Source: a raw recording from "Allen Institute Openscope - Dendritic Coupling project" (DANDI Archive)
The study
Awake head-fixed mice, free to run on a wheel, were habituated to Gabor-patch sequences and natural movies whose patterns were violated in later sessions. Two depths of visual cortex were imaged at once to ask whether coupling between apical dendrites and somata depends on how well visual input matches predictions.

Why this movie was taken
It is one excerpt of many recordings, not chosen for its content. Male mouse 656228 (Cux2-CreERT2;Camk2a-tTA;Ai93, 105 days), anteromedial visual area; GCaMP6f in layer 2/3 pyramidal neurons brightens as calcium rises with activity. Left: nominal 44 µm, aimed at apical dendrites (may include upper somata). Right: nominal 142 µm, aimed at cell bodies. Bright cells may ghost at the same spot in the other panel. Clip 0 to 50.12 s, 160 frames, about 0.3 s apart, each averaging 3 raw frames (9.5 Hz), so fast events are blurred. Motion-corrected and denoised by the authors; contrast fixed, set separately per panel; no scale. Movies, with 1 s blank between: 'worms' reversed 0.8–9.8 s; 'Touch of Evil' reversed 10.8–19.8 s; 'worms' forward then reversed 20.8–29.8 s; 'flower' forward then reversed 30.8–39.8 s; 'flower' reversed then forward 40.8–49.8 s. Recorded running speed is 0 throughout.

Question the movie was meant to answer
Which structures in each plane change brightness, when relative to the movies and blanks, and do changes in the two planes coincide?

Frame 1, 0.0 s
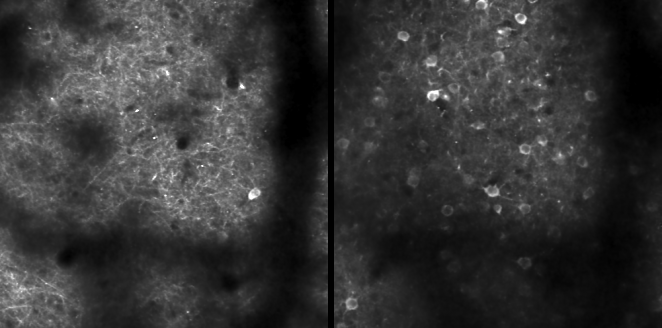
These are layer 2/3 pyramidal neurons of a higher visual area in an awake, stationary mouse, sampled at two depths. In cortex generally, their basal and perisomatic dendrites collect much of the feedforward and local input, while apical tufts near the surface receive much of the long-range feedback. Spikes can propagate back into the tufts, and dendritic events can influence firing. The experiment asks whether that exchange changes when visual input violates learned expectations. GCaMP6f reports calcium, so it follows spiking and dendritic events only indirectly and with lag.

The shallow plane is a dense felt of fine processes, probably mostly apical dendrites mixed with axons, plus one bright soma. The deeper plane holds scattered somata, many ring-shaped because the indicator is largely excluded from the nucleus; one extends clear dendrites. Dark bands shared by both planes are probably shadows of overlying blood vessels.

The first listed movie is still 0.8 s away, so this frame is a pre-stimulus reference. A few somata outshine their neighbours, but one frame cannot separate activity from high expression or resting calcium. A faint cell in the deep plane matches the position of the bright shallow soma, so it may be a ghost, and synchrony there would not demonstrate coupling.

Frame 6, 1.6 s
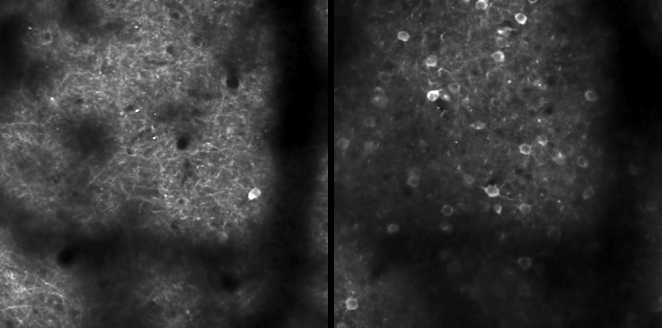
Ongoing activity is already running before the visual input, and a few deep neurons then become active around its start. In the shallow plane, several small bright processes, including one beside a vessel, fade by 0.6 s. They are probably stretches of dendrite or axon clearing calcium from earlier spontaneous events. A faint deep soma near the vessel shadow brightens by 0.6 s and then fades, with the movie not due until 0.8 s.

Once reversed 'worms' has begun, an upper deep soma brightens strongly at 0.9 s, holds at 1.3 s and dims by 1.6 s, probably after a brief spike burst. A previously near-invisible soma at the vessel's edge also emerges at 0.9 s and persists. The timing fits an onset response, but one trial cannot exclude spontaneous firing.

Most somata, including the bright shallow one, stay steady. No clear shallow rise accompanies the deep ones, so coupling is not shown here; these neurons' tufts may lie outside the shallow plane.

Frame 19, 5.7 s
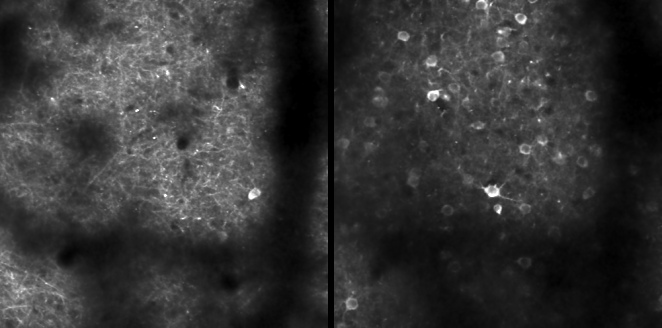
Activity during reversed 'worms' is sparse and staggered, with different layer 2/3 neurons and branches active in turn instead of one sustained population response. The vessel-edge soma that came up near onset has largely faded by 2.2 s. The shadow soma that flickered at 0.6 s then fires again, together with a diffuse soma elsewhere in the deep plane. Both peak at 2.2–2.5 s and clear by 3.8 s, so they may share input.

The planes next coincide at 3.2 s. A shallow forked process at a vessel shadow and a short segment in the felt light up from 2.8 s and fade by 4.1 s. A broad, dim deep soma beside the fork's upper arm rises from 2.2 s and falls with them. The shallow spot directly over that soma stays flat, so this is not a ghost, and it could be the fork's parent, though no connection is visible. The upper soma active near onset also fires again.

After a lull, several short shallow processes brighten from 5.4 s, and at 5.7 s the deep neuron with visible dendrites and its small neighbour fire, probably in bursts. The shallow processes include ones already bright at the start of the clip, when the dendrite-bearing cell was quiet, so they are probably not its branches. Common drive fits better, and at almost 5 s into the movie this is not an onset response.

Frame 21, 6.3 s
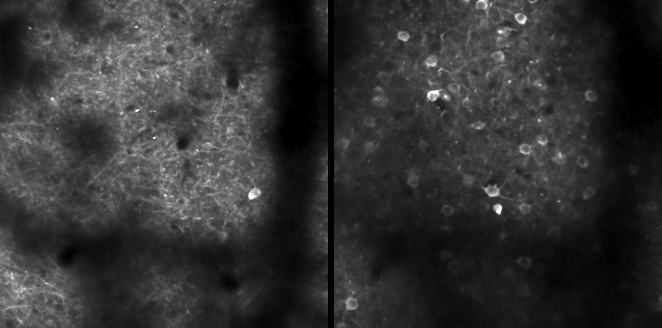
The two neighbouring deep neurons now part ways. The one with visible dendrites dims steadily from 5.7 to 6.3 s, and its proximal dendrites fade with it, as expected if it has largely stopped firing and is clearing calcium. Its small neighbour brightens further by 6.0 s and stays bright at 6.3 s, so it probably kept firing longer. This weakens the earlier suggestion of simple shared input: a common trigger is still possible, but their firing, inputs or calcium handling must differ.

The shallow structures divide in the same way. The processes that brightened first, at 5.4–5.7 s, have lost more than half their signal by 6.0 s and are back in the background by 6.3 s. A second, smaller set of shallow puncta, with one deep punctum, holds or peaks at 6.0 s alongside the small neighbour, then fades while its soma stays bright. Thin processes generally clear calcium faster than somata, partly because of their high surface-to-volume ratio. The second set could be pieces of the small cell or of neurons driven with it; timing alone cannot decide. Reversed 'worms' is still playing, so its offset did not cause these declines.

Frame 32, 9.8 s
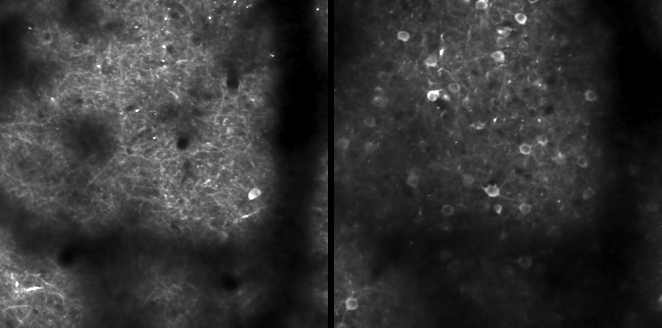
Near the end of reversed 'worms', activity appears across both planes after further staggered deep firing. The small neighbour of the dendrite-bearing cell stays bright to 6.9 s, falls to less than half its peak by 7.6 s and nears baseline by 8.2 s, as expected once bursting stops. Meanwhile the soma in the vessel shadow and the diffuse soma that fired together at 2.2 s are active together again. Both rise by 7.2–7.6 s, hold to 8.2 s and fade by 8.8–9.1 s without a clear shallow counterpart. Their repeated pairing suggests shared input or a connection.

A short row of shallow puncta brightens at 8.5–8.8 s with one deep punctum elsewhere, then fades. By 9.8 s many puncta and short processes are bright, including segments near the steady shallow soma and in the patch beyond the vessel. These are probably dendritic pieces or axonal boutons. In the deep plane, an elongated process, a small punctum and the upper soma that fired early in the movie also brighten from 9.5 s. The positions do not match, which argues against ghosting, but shared network drive could explain the coincidence. The rise is too early to be clearly caused by movie offset.

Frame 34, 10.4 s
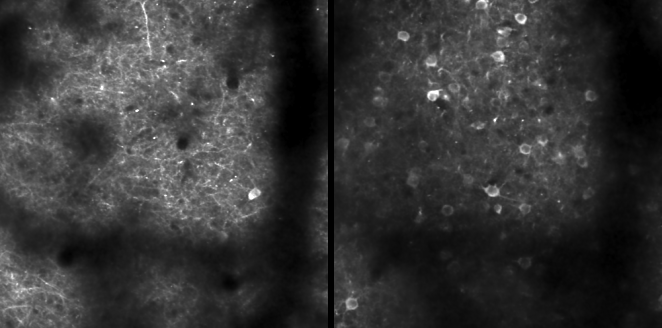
During the blank after reversed 'worms', the previous burst of shallow activity clears and a second, wider wave takes over. In the patch beyond the vessel, the bright segments weaken at 10.1 s and are largely gone by 10.4 s, leaving only fainter fibres. The segment near the steady shallow soma is still clear at 10.1 s before fading. In the deep plane, the elongated process dims over the same steps.

By 10.4 s a long, unbranched shallow process lights up along its visible length, having been barely distinguishable at 10.1 s, and about a dozen short segments scattered through the felt come up with it. The active shallow area is now about half as large again as at 9.8 s. The long process is probably a dendrite invaded by back-propagating spikes or a dendritic spike, though an axon is possible. Frames this slow cannot show which way the signal travelled.

Deep cells join in: the upper soma, climbing since 9.5 s and lying close to the process's inner end, peaks at 10.4 s, while a fainter cell below it and others near the vessel shadows rise. The shallow wave starts about 0.6 s after offset, so an offset response is possible, but the deep rises had already begun, so ongoing network activity is equally plausible.

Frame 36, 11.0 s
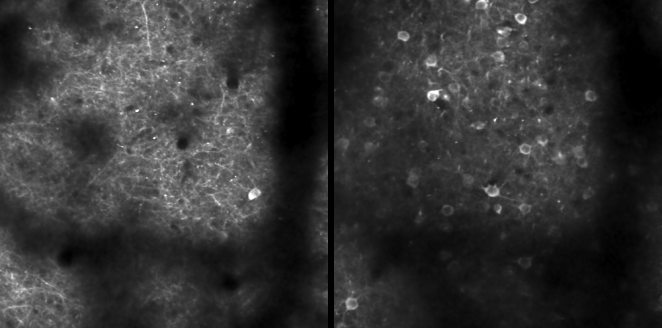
The blank-period wave reaches its peak and then clears abruptly, with little sign yet of a response to the new movie. The long shallow process and most of its companions brighten further at 10.7 s, when shallow activity is the most widespread so far, then lose about half their signal by 11.0 s. The long process dims along its whole visible length, which suggests a brief event spread through one branch. A few short segments fade sooner, by 10.7 s, so the branches do not act as one unit.

In the deep plane, the upper soma has already lost nearly half its signal by 10.7 s, while the long process is still gaining. Somatic calcium usually outlasts that of thin branches, so this order argues against the upper soma as the process's parent, despite its position beside the inner end. A small cell near the lower vessel shadow follows the process more closely, peaking at 10.7 s and falling by 11.0 s, but no connection is visible.

A short oblique segment near the steady shallow soma also brightens by 10.7 s and persists. Reversed 'Touch of Evil' starts at 10.8 s, so these rises are not responses to it. With only 0.2 s elapsed, GCaMP6f lag and frame averaging could still hide an onset response.

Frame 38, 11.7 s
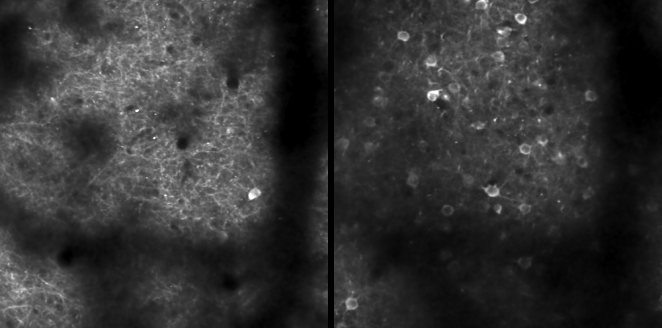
Calcium continues to clear in both planes, and the imaged neurons show no obvious population response to reversed 'Touch of Evil', now 0.9 s old. The long shallow process loses most of its brightness by 11.3 s and has merged with the surrounding fibres by 11.7 s. Its whole visible length fades, with no renewed rise, so its event was brief and not sustained by the new movie. The short oblique segment near the steady shallow soma also weakens and is gone by 11.7 s, so it was a transient too.

In the deep plane, a diffuse cell just above a ring-shaped soma near the vessel shadow dims more slowly: at 11.7 s it still keeps about half its peak signal, while the ring-shaped neighbour holds steady. That lag behind the shallow branches fits slower clearance in a cell body than in thin processes. Similar timing across planes shows only shared decay, not a dendrite–soma link. The earlier caution about indicator lag now matters less: GCaMP6f normally rises well within this time, although weak or sparse responses could still be missed.

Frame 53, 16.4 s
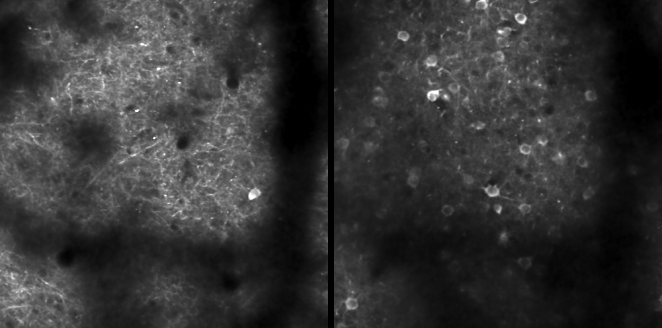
Layer 2/3 stays mostly quiet for the first several seconds of reversed 'Touch of Evil', then many shallow branches become active together. Through 13.9 s there are only isolated events, such as a cell at the deep plane's margin at 13.9 s. A few puncta brighten from 14.8 s, and at 15.1–15.8 s the segment near the steady shallow soma that was bright at the end of reversed 'worms' fires again. Its recurrence in a different movie and on different companions points to one branch with its own activity.

By 16.4 s long oblique segments near the central vessel, winding processes beyond the large vessel shadow and fibres on its far side have all brightened. Their simultaneous rise suggests either several branches of one active tuft or several neurons sharing input. In the deep plane, a faint soma within the lower vessel shadow comes up first, peaking at 16.1 s and already dimming at 16.4 s, while a small group of deep puncta rises with the shallow branches. The soma could have led one of them, but no connection is visible, and most other somata hold steady. At 5.6 s into the movie, this is not an onset response; a scene-driven or spontaneous event remains possible.

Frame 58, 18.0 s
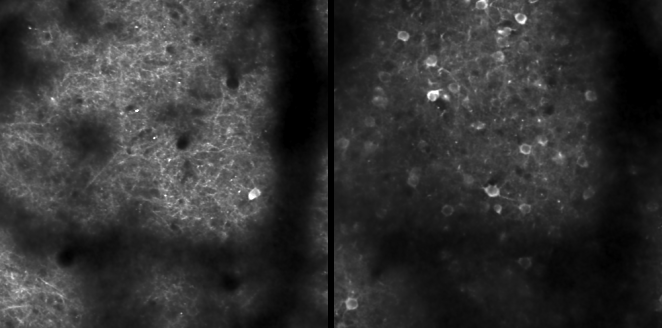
The widespread shallow event proves brief: calcium clears from its branches within about a second while reversed 'Touch of Evil' keeps playing, so movie offset cannot be the cause. The branches do not clear together. The oblique segments near the central vessel have weakened sharply by 16.7 s, while the winding processes by the large vessel shadow are still bright then and fade only by 17.0–17.3 s. This favours separate branches, perhaps from several neurons, that shared a trigger but differed in firing or calcium handling. A faint straight fibre remains visible throughout, so it probably reflects baseline fluorescence.

In the deep plane, the soma in the lower vessel shadow has dimmed by 16.7 s and nearly vanished by 17.0 s. Its transient is already past its peak when the branches light up, so it fits a slightly earlier burst in a cell sharing the same drive at least as well as a parent soma. The small group of deep puncta follows the winding processes more closely, holding to 16.7 s and fading by 17.3 s. Most other somata stay steady, and by 18.0 s only isolated shallow puncta are bright.

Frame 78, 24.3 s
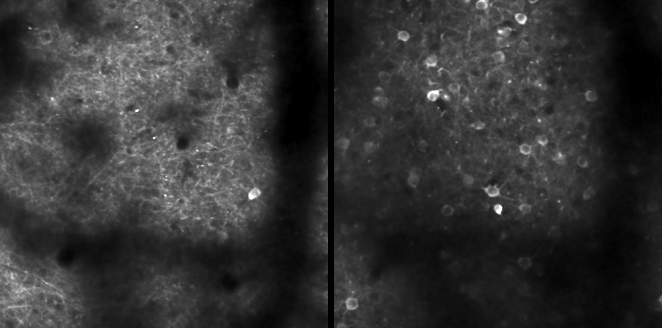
Small sets of layer 2/3 neurites and somata keep firing across the end of reversed 'Touch of Evil', the blank and the start of 'worms', with no population response at either transition. At 18.3 s two shallow branches meeting in a V, a curved segment and a short piece by a vessel shadow light together and are gone by 18.9 s. The V is probably a dendritic branch point. A short upright deep process fires with them, then again at 19.2 s without them, so the link is not obligatory.

A deep soma at the field margin flares at 18.9 s, before the movie ends at 19.8 s. A second margin cell climbs from 19.9 s and stays bright to 22.4 s, which could be an offset response or chance. A faint soma by the lower vessel shadow is already up by 19.5 s and brightens again at 20.8–21.1 s, so its activity did not start with 'worms'.

The small neighbour of the dendrite-bearing cell brightens modestly at 22.1 s, eases by 23.3 s and is intensely bright by 24.0 s, probably from a strong burst 3.2 s into 'worms'. The dendrite-bearing cell does not join, so their earlier joint activation was not obligatory. The few shallow puncta and the deep punctum that accompanied the small cell at 6.0 s brighten again, a modest repeated pairing across planes.

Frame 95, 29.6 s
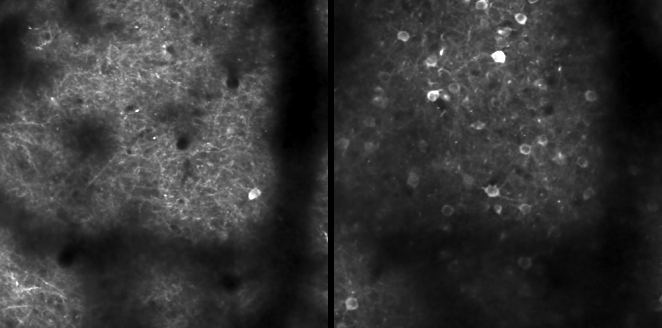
Layer 2/3 keeps passing activity between small, recurring sets of cells and branches as 'worms' plays. The small neighbour of the dendrite-bearing cell is still bright at 25.2 s but has lost most of its signal by 26.2 s. The diffuse deep soma and the soma in the lower vessel shadow, paired at 2.2 and 7.6 s, fire together again and fade by 27.1 s. At 27.4–27.7 s the vessel-shadow fork, its companion segment and the broad deep soma beside it rise weakly, as a set.

At 28.7 s the shallow V, curved segment and short piece of 18.3 s flare again. The upright deep process that joined them then stays flat, so it is not simply part of the same dendrite. A row of shallow puncta brightens with a deep punctum, as at 8.5 s.

By 29.6 s the upper deep soma is intensely bright, and a thin process running from it is clearer, as expected if a strong burst also loaded a dendrite. The elongated deep process and branches beyond the large vessel rise too, all as at 9.8 s, near the end of the earlier 'worms'. Puncta directly above the soma brighten more, relative to it, than in its earlier isolated bursts, so ghosting alone is unlikely. The movie ends at 29.8 s, so offset is not the trigger; a shared closing scene could be.

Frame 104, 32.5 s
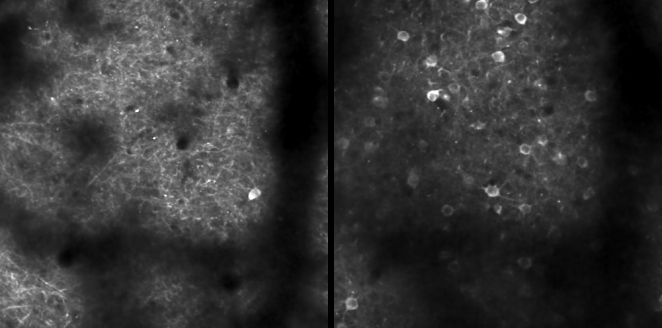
The upper deep neuron has probably ended its strong burst and is clearing calcium across the blank into 'flower'. Its soma is still intensely bright at 30.3 s, then dims through 30.6 and 30.9 s and is near its resting level by 32.2 s; the thin process running from it fades too. This decline began before 'flower' started at 30.8 s, so the new movie did not cause it. A slight brightening at 32.5 s may be renewed spiking, but rests on one frame.

A beaded oblique shallow segment lying just beside the soma's position is faint at 29.6 s, bright at 29.9–30.3 s and mostly gone by 30.6 s. It and the puncta directly above the soma keep step with the burst's peak and fade faster than the cell body, as expected for thin branches of this neuron or of one driven with it. The puncta are weaker but not gone by 30.6 s. Branches beyond the large vessel and the elongated deep process clear on a similar fast schedule.

Neither plane shows a broad response to 'flower' onset. At 31.8–32.5 s a few branches beyond the large vessel brighten about a second into the movie, a local event that may be scene-driven or spontaneous.

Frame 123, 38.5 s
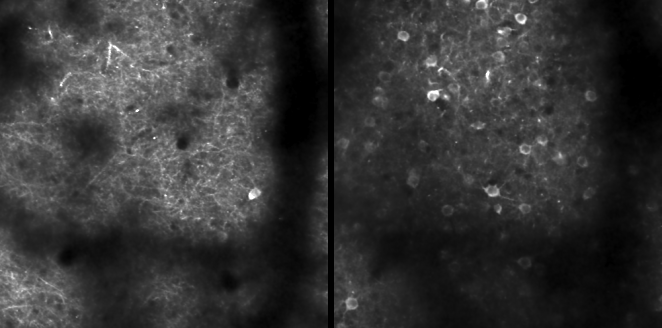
Layer 2/3 stays mostly quiet through 'flower', then a familiar set of shallow branches and some deep processes become active together. The upper deep soma is already dimmer at 33.1–33.4 s and duller still by 38.5 s, so any renewed spiking at 32.5 s was brief. A short shallow segment in the felt near the steady soma flares at 33.4 s and is gone by 35.3 s, without a clear deep partner.

By 38.5 s the two shallow branches meeting in a V have lit up, with the curved segment and the short piece: the same set as at 18.3 and 28.7 s. The three events come 7.5–7.9 s into three different movies, so no single scene explains them. They may be branches of one neuron or of neurons that reliably fire together. The V is probably a dendritic branch point, with calcium entering both daughters during a back-propagating burst or local dendritic spike.

In the deep plane a short curved process and an elongated one brighten too, while nearby somata do not clearly rise. The curved process lies almost beneath one arm of the V, but it was flat at both earlier V events, and the elongated one was flat at 28.7 s. Neither is therefore an obligatory stretch of the same dendrite, and shared input fits better. This precedes movie offset by 1.3 s.

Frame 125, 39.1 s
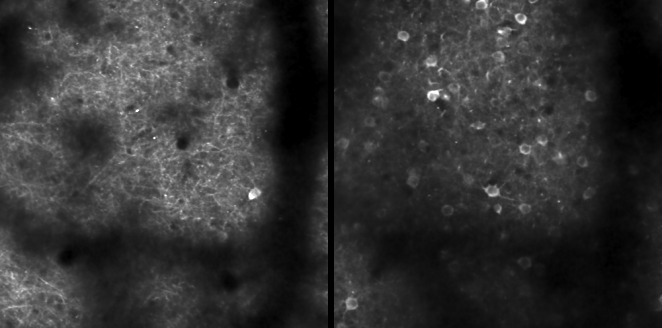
The branch event ends within about 0.6 s: calcium clears from the V-shaped dendrite and its companions while 'flower' is still playing, so movie offset is not involved. Both arms of the V dim together by 38.8 s and are only faint lines by 39.1 s, as expected if one brief spike or burst had loaded both branches. The curved segment and the short piece near the vessel shadow fade on the same schedule, so they probably shared that event or its trigger. Steady shallow puncta nearby keep their brightness, so the loss is specific to these processes.

In the deep plane, the elongated process also dims by 38.8 s and is nearly lost by 39.1 s, while the curved process beneath the V fades to a weaker outline. The planes therefore coincide in decline as well as rise, but fast clearance from thin processes would produce this with or without a direct connection. The neighbouring bright soma holds steady, giving no sign that it is the parent.

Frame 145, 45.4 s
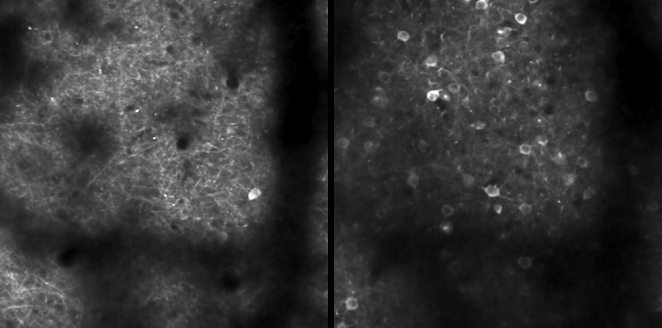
Layer 2/3 stays quiet across the end of 'flower', the blank and the first seconds of its reversed-then-forward version, apart from a few deep structures, then several deep neurons become active one after another. A small deep process or bouton begins to brighten at 39.4 s, before the movie ends at 39.8 s, and fades by 41.0 s, so it is not an offset response. The margin cell that rose after 'Touch of Evil' climbs again, faintly from 39.4 s and strongly from 39.7 s, and stays bright to about 43 s. Its repeat near two offsets is suggestive, but this rise began slightly early and it was silent at the other two so far. Neither plane shows a population rise after the 40.8 s onset.

By 44.1 s the soma at the edge of the lower vessel shadow has emerged, and its usual partner, the diffuse deep cell, follows and strengthens by 45.4 s. This is their fourth clear joint episode. The upper ring-shaped soma also brightens at 45.1–45.4 s. If direction switches midway, at about 45.3 s, all three began too early to be responding to it.

In the shallow plane only isolated puncta brighten by 45.4 s, probably boutons or short dendritic stretches. No extended branch accompanies the somata, so their firing gives no visible sign of widespread tuft activation here.

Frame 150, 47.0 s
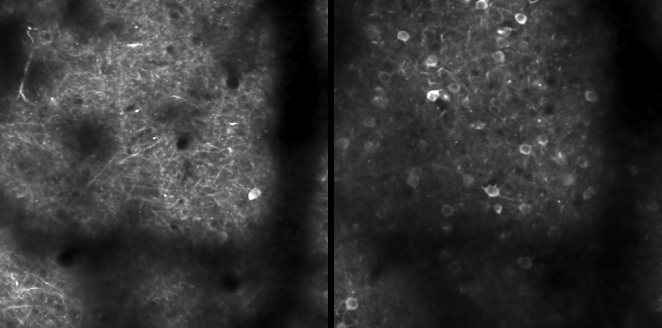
Many shallow branches now become active together while most deep somata that fired earlier are recovering. The soma at the lower vessel shadow's edge brightens once more at 45.7 s, then falls to a quarter of that peak by 46.6 s. The upper ring-shaped soma is back to rest by 45.7 s, while the diffuse cell stays raised.

The shallow plane stays mostly quiet through 46.3 s. By 46.7 s a forked process at a vessel shadow, oblique segments near the central vessel, several short segments and branches beyond the large vessel have all brightened. The fork and a short segment higher in the felt are the pair that fired together at 3.2 and 27.7 s, and the oblique segments are ones active at 16.4 s, so known sets are combining anew. The fork gains further by 47.0 s while the oblique segments level off, so calcium entry is not identical across branches. The wide spacing favours several neurons sharing input, perhaps long-range feedback.

One deep partner does appear: the broad, dim soma beside the fork's upper arm rises from 46.6 s and is clear at 47.0 s, as it was in the fork's earlier events. It is the best candidate yet for a soma and its own apical branch, though no connection is visible. If direction switches near 45.3 s, the 1.4 s delay makes a direct response doubtful.

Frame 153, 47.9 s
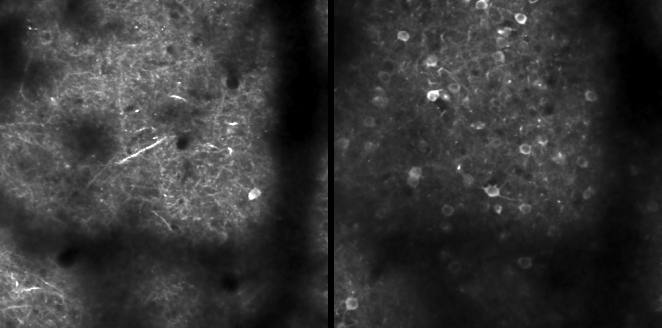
The shallow activity now splits into two successive events: the first set of branches clears calcium while a second set loads. The forked dendrite is still bright at 47.3 s, then dims along its whole length and is only a trace by 47.9 s; a short segment higher in the felt fades too. In contrast, one oblique segment near the central vessel, level through 47.3 s, brightens strongly at 47.6 s and again at 47.9 s. A curved segment and branches beyond the large vessel rise with it. This renewed calcium entry probably reflects further bursts or sustained dendritic input, and supports several independently active neurons.

By 47.9 s a deep soma near the lower vessel shadow and a small deep punctum brighten. The punctum lies almost beneath the oblique segment's inner end, so it could be its descending dendrite cut in cross-section; its shape argues against a simple ghost. The soma could be a parent, but no connection is visible. The movie is still playing, so offset is not the trigger.

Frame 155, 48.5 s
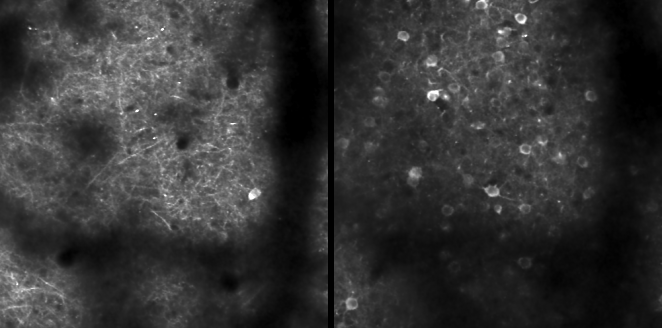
The second set of shallow branches now clears calcium, while a third set fires one brief event with a deep soma. The oblique segment near the central vessel is already dimmer at 48.2 s and a thin line by 48.5 s. The curved segment stays bright until 48.2 s, then drops too, and the branches beyond the large vessel weaken. Against this trend, a straight process higher in the felt, a short segment near the central vessel and another at the lower vessel shadow start at 47.9 s, peak at 48.2 s and largely fade by 48.5 s. A row of puncta then brightens at 48.5 s with a deep punctum, the pairing of 8.5 and 28.7 s. Such staggered timing supports several neurons over one tuft firing as a unit.

In the deep plane, the small punctum beneath the oblique segment fades by 48.2 s, in keeping with a descending dendrite but not proof of it. The soma near the lower vessel shadow starts at 47.9 s, peaks at 48.2 s and has dimmed at 48.5 s. It therefore lags the oblique segment but matches the third set step for step, making these branches the better candidates for its dendrites. One shared event cannot exclude common drive. 'Flower' is still playing, so offset is not the cause.

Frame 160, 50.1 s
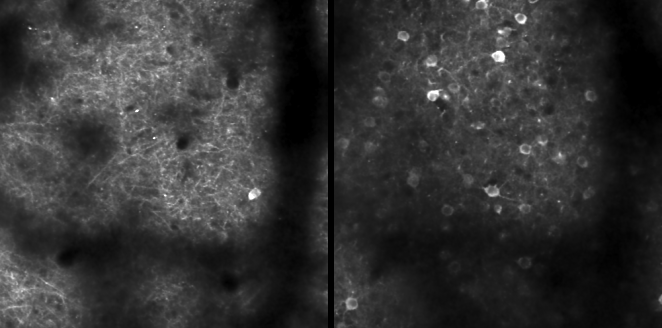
Layer 2/3 ends the clip with its planes diverging: the last shallow branches clear calcium, then one deep neuron fires strongly without them. Most of the oblique, curved and lower-vessel segments have merged into the felt by 49.2 s. The deep soma near the lower vessel shadow falls sharply by 48.9 s and is close to its resting level by 49.2 s, consistent with a short burst ending.

The upper ring-shaped soma, at rest at 49.2 s, then brightens steeply at 49.5 s, intensifies at 49.8 s and stays bright at 50.1 s, probably reflecting sustained or repeated spiking. A thin process reaching it also becomes clearer, perhaps a calcium-loaded dendrite. A cell at the field margin emerges at 49.2 s and remains visible. Both rises precede movie offset at 49.8 s, and the remaining 0.3 s is too short to judge an offset response.

This is the neuron that burst at 29.6 s, but the oblique segment and the branches bright then stay dark now; only a faint glow appears directly above the soma, weak enough to be a ghost. Strong firing in this cell is therefore not always matched in the shallow plane. Either those branches belong to other cells, or back-propagation fails to load them. In layer 5 neurons, many somatic events likewise fade before reaching the tuft (PMC6974354).

